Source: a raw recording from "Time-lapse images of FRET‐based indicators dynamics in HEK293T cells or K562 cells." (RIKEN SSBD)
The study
Clustered protocadherins are cell-surface adhesion proteins involved in neuronal self-recognition. Two separately transfected populations of live human HEK293T cells were co-cultured and imaged 24 h later on an Olympus FV1000 confocal. The collection compares original with optimized linkers and matched with mismatched protocadherin pairs.

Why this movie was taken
It is one recording of the matched chimera pair with optimized linkers. The chimera is mouse γB2 with EC2-EC3 from γA3, lacking the intracellular domain. One population carries the donor mTurquoise2 in EC1, the other the acceptor Venus in EC5. Both panels show the same 27.6 x 7.2 µm field at a cell-cell contact: top, cyan, donor (405 nm excitation); bottom, yellow, acceptor excited directly at 515 nm (not a FRET channel). One plane, 60x, 60 frames about 1.06 s apart, 0 to 62.4 s. Between frames 10 (9.5 s) and 11 (10.7 s) a full-power 515 nm pulse was aimed at an undrawn 2.8 µm circle, about 29% from the left and 40% from the top of each panel, to bleach Venus. In this assay, donor brightening there would indicate FRET. Images are lightly smoothed, enlarged to 0.046 µm per pixel, with fixed contrast per channel and no drift or fading correction; the brightest acceptor pixels saturate.

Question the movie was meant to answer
Does donor signal in the bleached spot change after the acceptor is bleached, and how do both channels behave there and elsewhere over the minute?

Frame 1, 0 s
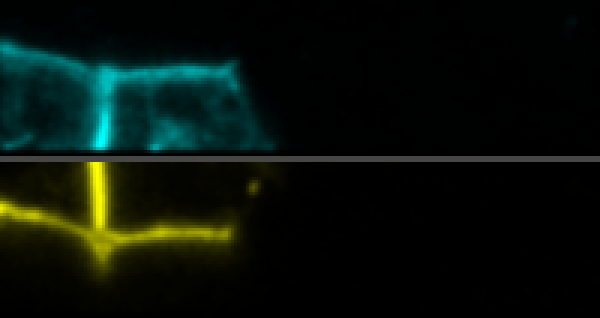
Four HEK293T cells, or parts of them, probably meet here: two carrying donor protocadherin on one side of a shared contact and two carrying the acceptor version on the other. From other work, clustered protocadherins adhere through antiparallel trans dimers in which EC1–EC4 of one cell pair with EC4–EC1 of the other (PMC8901172); matching EC2–EC3 domains largely set partner specificity. That arrangement should bring mTurquoise2 in EC1 near Venus in EC5, so Venus could drain energy from the donor. Bleaching Venus should then release donor fluorescence.

The contact is already assembled. Donor and acceptor each form a continuous band along the shared border, which ends near the donor cell's corner, while the donor cell's free edge beyond it is only about a third as bright. This suggests the protein is trapped by partners at contacts. Each population also lines a bright contact between its own cells, as expected for homophilic binding. Neither should give donor–acceptor FRET, except perhaps at the four-cell junction, where a tapering tail of acceptor membrane reaches 1–2 µm between the two donor cells. There the donor–donor contact is also broader and dimmer than farther along. The donor cells hold diffuse and patchy internal signal, probably protein in the secretory pathway.

The planned bleach falls on the mixed border. Nothing has been bleached yet, so this frame shows co-accumulation, not FRET.

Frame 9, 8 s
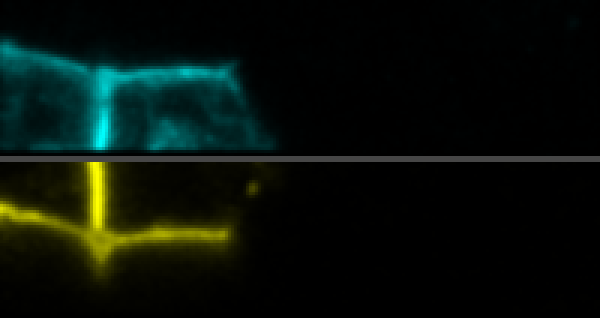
The adhesive contact is holding steady in the last seconds before the bleach, so this interval sets the baseline. The mixed border keeps its course and continuous donor and acceptor bands, and both same-population contacts stay put. That fits protocadherin held in place by its partners. In other work, trans and cis binding build zipper-like assemblies, though a steady band could also hide molecules exchanging within it.

The donor cells are livelier inside. A short curved structure near the edge of view in one donor cell changes its angle within a second, then is lost as a distinct object, with only faint signal left along that edge. It was probably a tubular secretory or endosomal carrier that moved out of the plane or field.

The acceptor's border and its small isolated spot dim slightly, probably because imaging slowly bleaches Venus. The donor border shows no clear matching rise, so FRET remains untested, and this background fading must be allowed for after the pulse.

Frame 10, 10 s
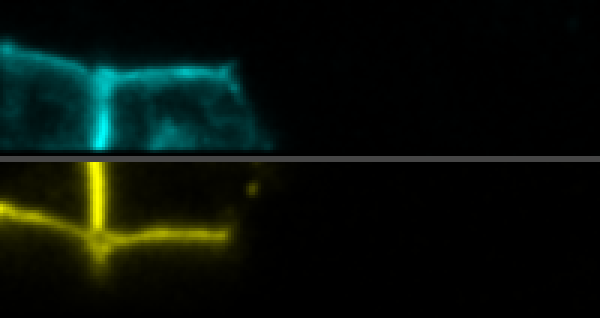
The contact is still unbleached at about 9.5 s, the last time point before the pulse. Its adhesive assemblies have kept their layout: donor and acceptor still line the mixed border without a gap, and both same-population contacts stay bright. Any sudden local acceptor loss in the next frame can therefore be put down to the pulse.

The acceptor tail between the two donor cells keeps its length and width, with only slight flicker in its outline, so the membrane at the four-cell junction is also stable on this timescale. Because some donor–acceptor pairing may occur there, the safest internal controls are the far half of the donor–donor contact and the mixed border on the other side of the junction, which the pulse should not reach.

Inside the donor cells, the faint patches continue to rearrange, consistent with moving secretory or endosomal compartments. The border shows no clear donor rise, so FRET remains untested.

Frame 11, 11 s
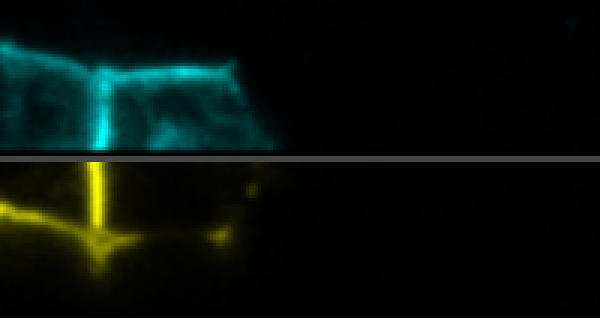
The pulse has destroyed Venus fluorescence in the middle of the mixed border, but the contact itself survives. Acceptor signal there falls to about a tenth over roughly 3 µm. The edge of the beam also reaches farther: the stub by the four-cell junction loses about a quarter of its acceptor signal, and the patch near the donor cell's corner and the isolated spot about 30% each, while the acceptor–acceptor contact loses only about 5%. The donor band runs unbroken through the gap, so the acceptor protein is probably still there, but dark. The gap's fairly sharp ends suggest that little unbleached protocadherin slid in during that first second, consistent with partners holding it in place.

Donor signal along the bleached stretch jumps by about 21%, far beyond its 1–2% frame-to-frame variation. The donor–donor contact and the unbleached mixed border across the junction change by 1% or less, which argues against a general focus shift. This is the change expected if mTurquoise2 in EC1 had been losing energy to Venus in EC5 across matched trans dimers, and is the first sign of FRET here. Venus photoconverted into a cyan-emitting form could look similar, and one frame cannot show whether the rise lasts.

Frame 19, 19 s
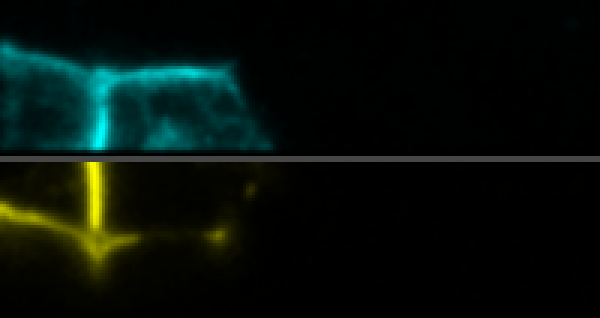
The adhesive contact holds its protocadherin nearly in place for the next eight seconds. The bleached gap keeps its ends, and the faint thread of acceptor signal across it rises only from about 10% to 13% of the starting level, so little unbleached Venus protein has entered from either side. Freely diffusing membrane proteins would usually blur such a gap over this time. Slow exchange fits molecules held by trans partners, probably reinforced by cis contacts. The missing intracellular domain evidently isn't needed for this retention; in other work, a related protocadherin lacking it builds ordered zigzag arrays at cell contacts (PMC11830823).

The donor band along the bleached stretch stays about 22% above its starting level throughout. Persistence makes a one-frame focus flicker unlikely and strengthens the FRET reading: while the partner Venus stays dark, mTurquoise2 should stay unquenched. Photoconverted Venus would also persist, so it remains possible.

The acceptor patch by the donor cell's corner and the isolated spot, both partly bleached by the pulse, change little further, so the patch is not visibly draining into the gap. Both same-population contacts hold their positions apart from a slight common drift.

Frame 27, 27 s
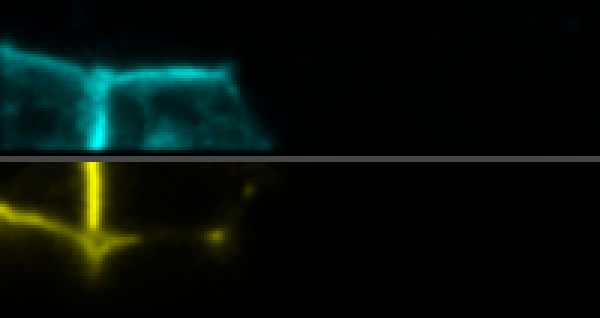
Protocadherin in the bleached stretch is still barely exchanging about 16 s after the pulse. The acceptor gap keeps both ends, and its faint thread stays near an eighth of the original signal without filling further, so trans partners, probably helped by cis contacts, still seem to hold the protein in place. The donor band there stays about a fifth above its starting level while its Venus partners stay dark. That continues to fit unquenched mTurquoise2, though photoconversion remains possible.

The space beside the donor–donor contact changes more. From about 21 s, hazy signal gathers along the contact's far half in one donor cell, with a small spot at 23 s that is soon lost as a distinct object; from about 24 s the haze extends toward the junction. This could be secretory or endosomal carriers near the membrane, or part of the contact tilting through the focal plane. The contact itself holds its intensity: its half nearer the junction is broader and dimmer than the far half, as it was at the start, and gains a few percent rather than losing signal.

The acceptor–acceptor contact, corner patch and isolated spot shift slightly the same way, probably from small cell or stage movement.

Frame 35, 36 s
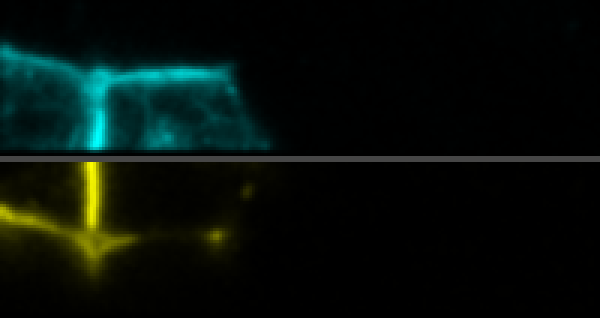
Protocadherin in the bleached stretch still hardly exchanges, now about 25 s after the pulse. The acceptor gap keeps its width of about 3.5 µm and only a trace of its thread remains, so unbleached Venus protein is not refilling it from the junction stub or the corner patch. The continuous donor band shows that the adhesion persists, with slow turnover probably set by trans and cis binding.

Donor signal along that stretch is undiminished at roughly a quarter above its starting level. With Venus still dark, mTurquoise2 should remain unquenched, and donor bleaching by imaging is evidently too small to see here. The acceptor corner patch and isolated spot dim slightly, as expected for slow Venus bleaching.

Beside the donor–donor contact, a small spot appears at 29 s and is soon lost, and the haze near the junction thins by 36 s, while a faint streak lies farther along. This shifting pattern favours moving secretory or endosomal carriers over membrane tilt alone. The other donor cell's internal patch also becomes more compact, probably as compartments rearrange.

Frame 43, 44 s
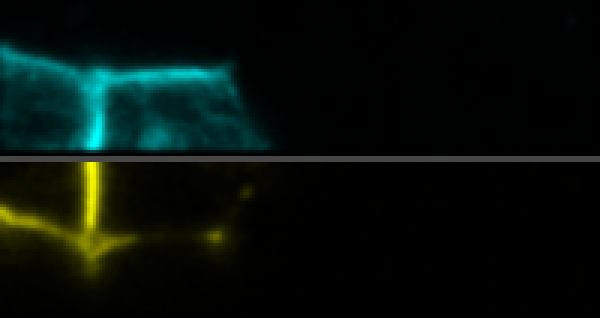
Protocadherin in the bleached stretch remains locked in the contact about 34 s after the pulse. The acceptor gap keeps both ends, with only a barely detectable thread across it, so neither sideways movement nor delivery from inside the cell has restored much fluorescent protein. The lack of recovery also argues that most of the Venus was destroyed rather than briefly switched to a dark state, from which YFPs can return. The donor band there holds steady through these eight seconds, as expected if mTurquoise2 stays unquenched, although photoconverted Venus is still not excluded.

The donor–donor contact stays broad and dimmer near the junction but narrow and bright farther along. Such a lasting difference suggests that its membranes tilt or separate slightly there, alongside the carrier movement I favoured at 36 s. In the neighbouring donor cell, the internal patch quickly loses its bright spot and spreads softly, probably as secretory or endosomal compartments move through the focal plane.

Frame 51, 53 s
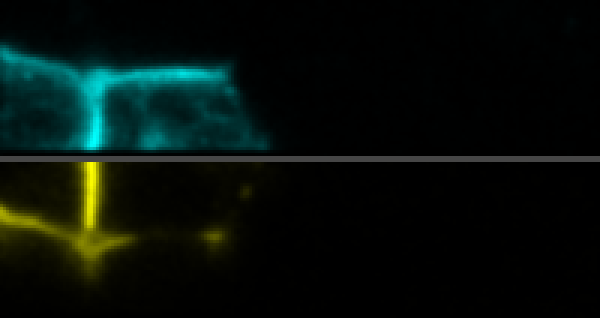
Protocadherin in the bleached stretch remains immobile on this timescale, about 42 s after the pulse. The acceptor gap is still nearly empty and keeps its ends, so neither flanking membrane nor internal stores have supplied much fluorescent protein. This extends the evidence for slow turnover at the matched contact, probably set by trans pairing plus cis contacts.

The donor band there stays continuous and still about a quarter above its starting level, with no fading. The far half of the donor–donor contact, which has no Venus partner, also holds its intensity to within about 1%, so neither renewed quenching nor donor bleaching is evident. The acceptor's corner patch and isolated spot do dim, without any matching gain in the gap, as expected for imaging fade of Venus.

Inside the donor cells, faint spots near the membrane come and go and the internal patch changes outline slightly, consistent with continuing carrier movement. No new event alters the FRET reading, and this recording alone still cannot exclude photoconversion.

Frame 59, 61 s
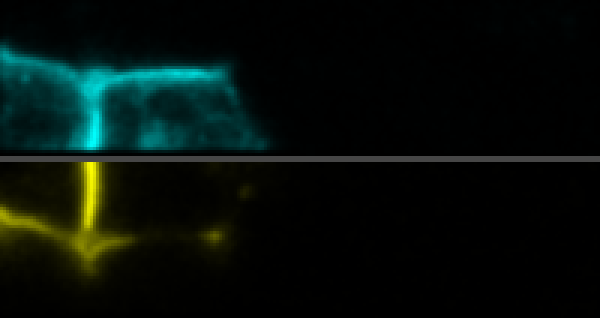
Protocadherin in the bleached stretch has hardly exchanged by about 51 s after the pulse. The acceptor gap is still nearly empty between the junction stub and the corner patch, so most protein at this matched contact turns over more slowly than the movie lasts. Trans pairing, probably with cis contacts, would explain that retention.

The donor band across the gap stays continuous and steady, still at least a fifth above its starting level, with no sign of renewed quenching while Venus is dark. An abrupt brightening at the pulse, followed by persistence, fits FRET between mTurquoise2 in EC1 and Venus in EC5. The far half of the donor–donor contact stays within a few percent of its own baseline, so this is not a general donor brightening, although this recording by itself does not exclude photoconversion.

The acceptor's isolated spot dims further, as expected for imaging fade. The donor cells' internal patches change only subtly, and both same-population contacts persist.

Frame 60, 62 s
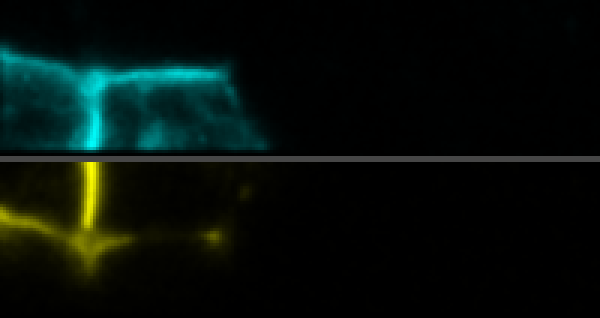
The matched contact changes little in this last second. About 52 s after the pulse, the acceptor protein is still nearly immobile: the gap holds only a barely visible thread, while the junction stub and corner patch remain on either side. The donor band runs unbroken across it, so adhesion persists while Venus stays dark. The gap reports turnover of the acceptor protein only. Donor molecules could exchange unseen, since any newcomers would also meet bleached partners.

A tiny spot in one donor cell and slight changes at the four-cell junction are within the usual flicker, probably from carriers or membrane crossing the focal plane.

Over the minute, the donor's jump of about a fifth at the pulse and its persistence favour FRET across matched trans dimers. Three other matched recordings in the collection rise by 11–21%, while two mismatched ones rise only 2–4% although the pulse removes over 80% of their Venus. That speaks against photoconverted Venus as the main source; an acceptor-only bleach would settle what small part it plays.

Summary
Clustered protocadherin gathers where HEK293T cells touch. Two donor and two acceptor cells probably meet here, and both proteins line their shared border while the donor cell's free edge is only about a third as bright, as if partners trap the protein at contacts. From other work, antiparallel EC1–EC4 trans dimers (PMC8901172) should bring mTurquoise2 in EC1 near Venus in EC5 of the facing cell.

From 0 to 9.5 s the contact held steady. At 10.7 s the pulse had darkened Venus to about a tenth along roughly 3 µm of the border, leaving a stub at the four-cell junction and a patch at the corner, both partly bleached by the beam's edge. The donor band stayed unbroken and brightened by about 21%. Through 62 s the gap stayed nearly empty, so acceptor protein exchanged very slowly, probably held by trans pairing and cis contacts. The donor band kept its gain. Meanwhile the donor cells' internal compartments rearranged, haze and spots passed beside the donor–donor contact from about 21 s, and all the contacts drifted together by about 0.4 µm.

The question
Yes, the donor changes. Its signal in the bleached stretch rises about 21% between 9.5 and 10.7 s, as Venus disappears, and stays 20–25% up through 62 s with no decline. This favours FRET across matched trans dimers, with an apparent efficiency near 17%. Venus there stays at 10–13% of its starting level throughout (11, 27, 53 and 62 s frames).

Elsewhere, donor signal on the far donor–donor contact and on the unbleached mixed border changes by 1% or less at the pulse; the far donor–donor contact then stays within about 2% to the end. The acceptor's isolated spot and corner patch each lose about 30% at the pulse, then fade further, while the unbleached mixed border loses about 18% by the end. The acceptor–acceptor contact falls about 12%, and saturation could hide more.

The unchanged controls argue against a general focus shift. Three other matched recordings rise 11–21%, and two mismatched ones only 2–4% although the pulse removes over 80% of their Venus, so the rise depends mainly on matching rather than on photoconverted Venus. A small contribution from photoconversion is not excluded, and these are few recordings.

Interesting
1. Acceptor protein barely refills the gap in about 52 s, by no more than about 6% even after allowing for fading, despite lacking its intracellular domain. Extracellular binding may be enough to immobilise it; in other work, γB4 protocadherin without that domain forms ordered zigzag arrays at contacts (PMC11830823). I am confident of the slow recovery, less so of the cause. Longer recovery at contacts, on free membrane, and with trans- or cis-binding mutants would test it. Bleaching the donor would show whether its side is equally immobile.

2. A tapering tail of acceptor membrane reaches 1–2 µm between the two donor cells at the four-cell junction throughout. Matched adhesion may draw a small protrusion into that seam. I am moderately sure of the tail, but it could be tilted or out-of-focus membrane. Z-stacks and mismatched pairs would help.

3. The donor–donor contact is uneven from the first frame, broader and dimmer near the junction, and that part brightens by about a tenth over the minute while haze and spots come and go beside it. Its membranes may be tilting there, carriers may be moving protein nearby, or fading Venus in the tail may be releasing a little donor signal. I have low confidence in the cause. A membrane dye, Rab markers and fast volume imaging could separate these.

